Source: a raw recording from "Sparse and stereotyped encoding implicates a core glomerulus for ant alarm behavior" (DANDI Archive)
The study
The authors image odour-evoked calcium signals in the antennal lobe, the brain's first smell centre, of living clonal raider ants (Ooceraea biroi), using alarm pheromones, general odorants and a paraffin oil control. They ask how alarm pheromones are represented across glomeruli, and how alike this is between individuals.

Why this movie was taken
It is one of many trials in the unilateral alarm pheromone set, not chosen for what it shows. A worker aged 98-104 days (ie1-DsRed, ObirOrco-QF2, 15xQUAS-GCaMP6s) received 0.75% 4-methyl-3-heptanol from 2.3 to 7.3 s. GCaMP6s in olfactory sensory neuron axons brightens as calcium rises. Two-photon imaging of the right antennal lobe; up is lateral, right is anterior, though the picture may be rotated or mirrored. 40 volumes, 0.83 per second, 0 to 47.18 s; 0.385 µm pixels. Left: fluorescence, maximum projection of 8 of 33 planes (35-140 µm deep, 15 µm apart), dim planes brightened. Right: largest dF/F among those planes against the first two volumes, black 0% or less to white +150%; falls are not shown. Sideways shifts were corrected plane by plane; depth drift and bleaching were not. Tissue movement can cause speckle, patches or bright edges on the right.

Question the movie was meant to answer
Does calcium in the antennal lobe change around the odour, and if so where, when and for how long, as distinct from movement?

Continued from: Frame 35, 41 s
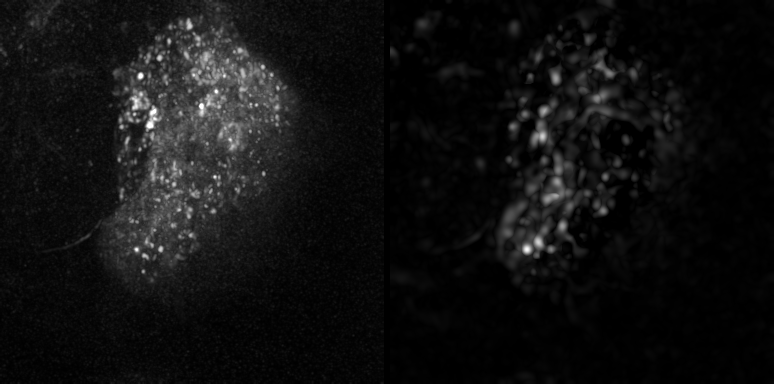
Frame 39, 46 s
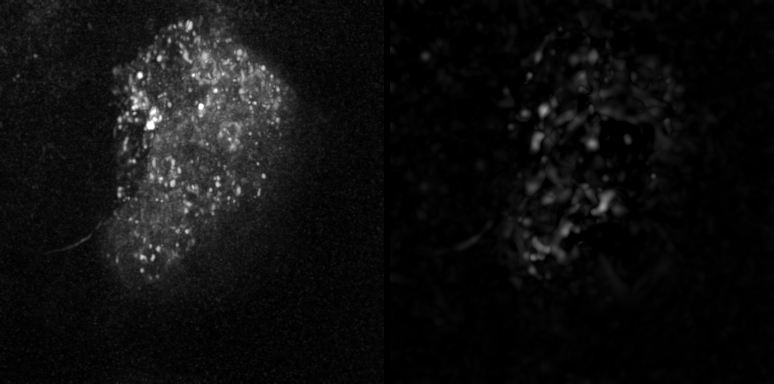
The antennal lobe alternates between depths and swings back toward its earlier position at 46 s. This dF/F, up to nearly 39 s after the odour ended, is therefore probably still movement rather than sensory input. The very bright spot at the medial end fades by 42 s as its neighbour peaks, as expected if adjacent specks pass through the sampled planes. At 44 s the medial-margin band returns and the lateral patches soften. One volume later that band is gone, and much of the 42 s layout is restored, including the wedge in the medial half. The lobe is probably revisiting a similar displaced position; calcium bursts would have to recur together in many separate axons.

At 46 s most patches collapse as the medial ring-shaped profile re-forms and the fine process outside sharpens, with a dF/F streak. On the medial half's flank, a spot that strengthened through 45 s spreads into a hook. Spontaneous calcium there is possible, but a similar hook accompanied the swing back at 38 s.

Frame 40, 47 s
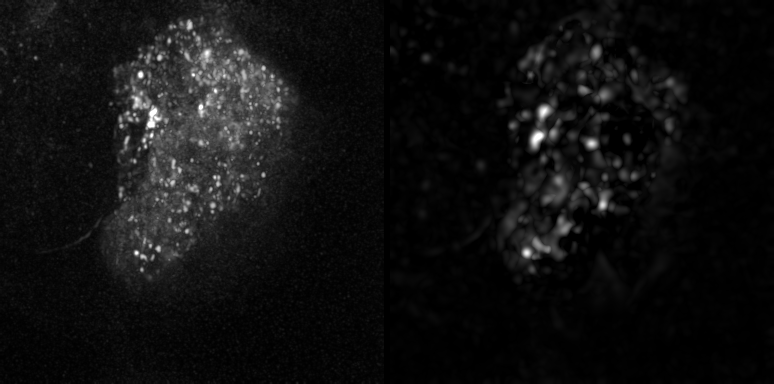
The antennal lobe is displaced once more as the recording ends, so this broad dF/F rise, nearly 40 s after the odour, is most likely movement rather than sensory input. Within one volume (about 1.2 s) the already thin central ring dissolves into haze and the medial ring-shaped profile breaks into specks. The fine process outside the lobe weakens, as does its dF/F streak, but both stay visible. Calcium entering the lobe's axons would not take these ring outlines apart.

Two patches along the lobe's side, already present at 46 s, brighten sharply in place. Spontaneous calcium there is possible, but they lie beside very bright axons, where a small shift gives a large dF/F. The very bright spot at the medial end also returns, while the hook shrinks to a compact patch.

Across the trial, no glomerulus shows a rise tied to the pulse and followed by decay that is separable from movement. The two medial spots of 7–8 s are the best timed, but they arose as specks rearranged. A weak or brief response, or one in planes not shown, could still be hidden, so this is not evidence that the ant failed to detect the pheromone.

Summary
Olfactory sensory neurons send axons from the antenna into the antennal lobe, where GCaMP6s reports calcium in this sensory input. Odour opening receptor–Orco channels should raise calcium in a few compact glomeruli, then let it decay. In other trials of this set such responses begin at about 7–8 s, peak near 9–12 s and fade over many seconds. Here the lobe instead repeatedly changed depth. At 0–1 s it was quiet, with clear ring-shaped axon profiles. Weak, edge-like rises began at about 2 s, with the middle and medial parts brightening but not the anterior edge, and grew in the medial half by 7 s. A medial hook-shaped spot appeared at 8 s and came and went between 12 and 19 s, losing up to two-thirds of its dF/F in one volume, too fast for normal GCaMP6s decay. Broad rises at 12, 23, 30, 36 and 40–41 s came as ring outlines broke up. They largely subsided at 13, 29, 35 and 46 s as outlines returned, most completely at 35 s. By 47 s the lobe was displaced again and the central ring had become haze.

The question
The movie answers this only partly. dF/F changes around the odour, first weakly at 2 s and then medially by 5–8 s, but I cannot assign any rise confidently to sensory input. The 2 s rise is earlier than glomerular responses in other trials and looks like tilt. The best-timed candidates are two medial spots that brighten at 7–8 s, when responses are expected; outlasting the nominal pulse does not count against them. However, the brighter one overlies specks that appear as a ring profile breaks up, the mean fluorescence there barely rises, and it then follows the lobe's movement. A second trial of the same odour in this ant shows no comparable spot at the same place. The same ant given 12% 4-methyl-3-heptanone shows medial patches building from about 7 s and peaking at about 12–14 s, so the preparation can probably report odour, although that trial also moves. The later signal here is mostly movement: the collapses at 29 and 35 s coincide with recovered outlines. No response location or duration can be given. A weak, brief or unsampled response, or a fall in calcium, could be hidden, and the lobe dims by about 13% over the trial. A related study excluded a small number of trials from part of its analysis because of motion artefacts (PMC11265976).

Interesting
1. The lobe moves irregularly, sometimes alternating each volume (15–19 s). Muscle, gut or haemolymph pumping could drive this. I am confident of movement but not of its cause or true rate. Fast single-plane imaging of the calcium-independent DsRed, if visible there, alongside video of the body would test it.

2. Bright axons form rings at 0 s, and these break into specks at other depths. Sensory axons may end in a shell around glomerular rims; in another ant's alcohol-pheromone trial, one responding patch is itself a ring. I am moderately confident. Finely spaced stacks with a synaptic or neuropil stain would test this, and would separate swollen terminals from autofluorescent granules of old age.

3. Several medial-end patches recur at similar places at 17, 25, 36 and 47 s. Lasting displacement is likeliest, but spontaneous or prolonged calcium in a few axons is possible; my confidence in calcium is low. Repeated odour, paraffin oil and no-stimulus trials in the same ant, corrected in three dimensions, would separate these.

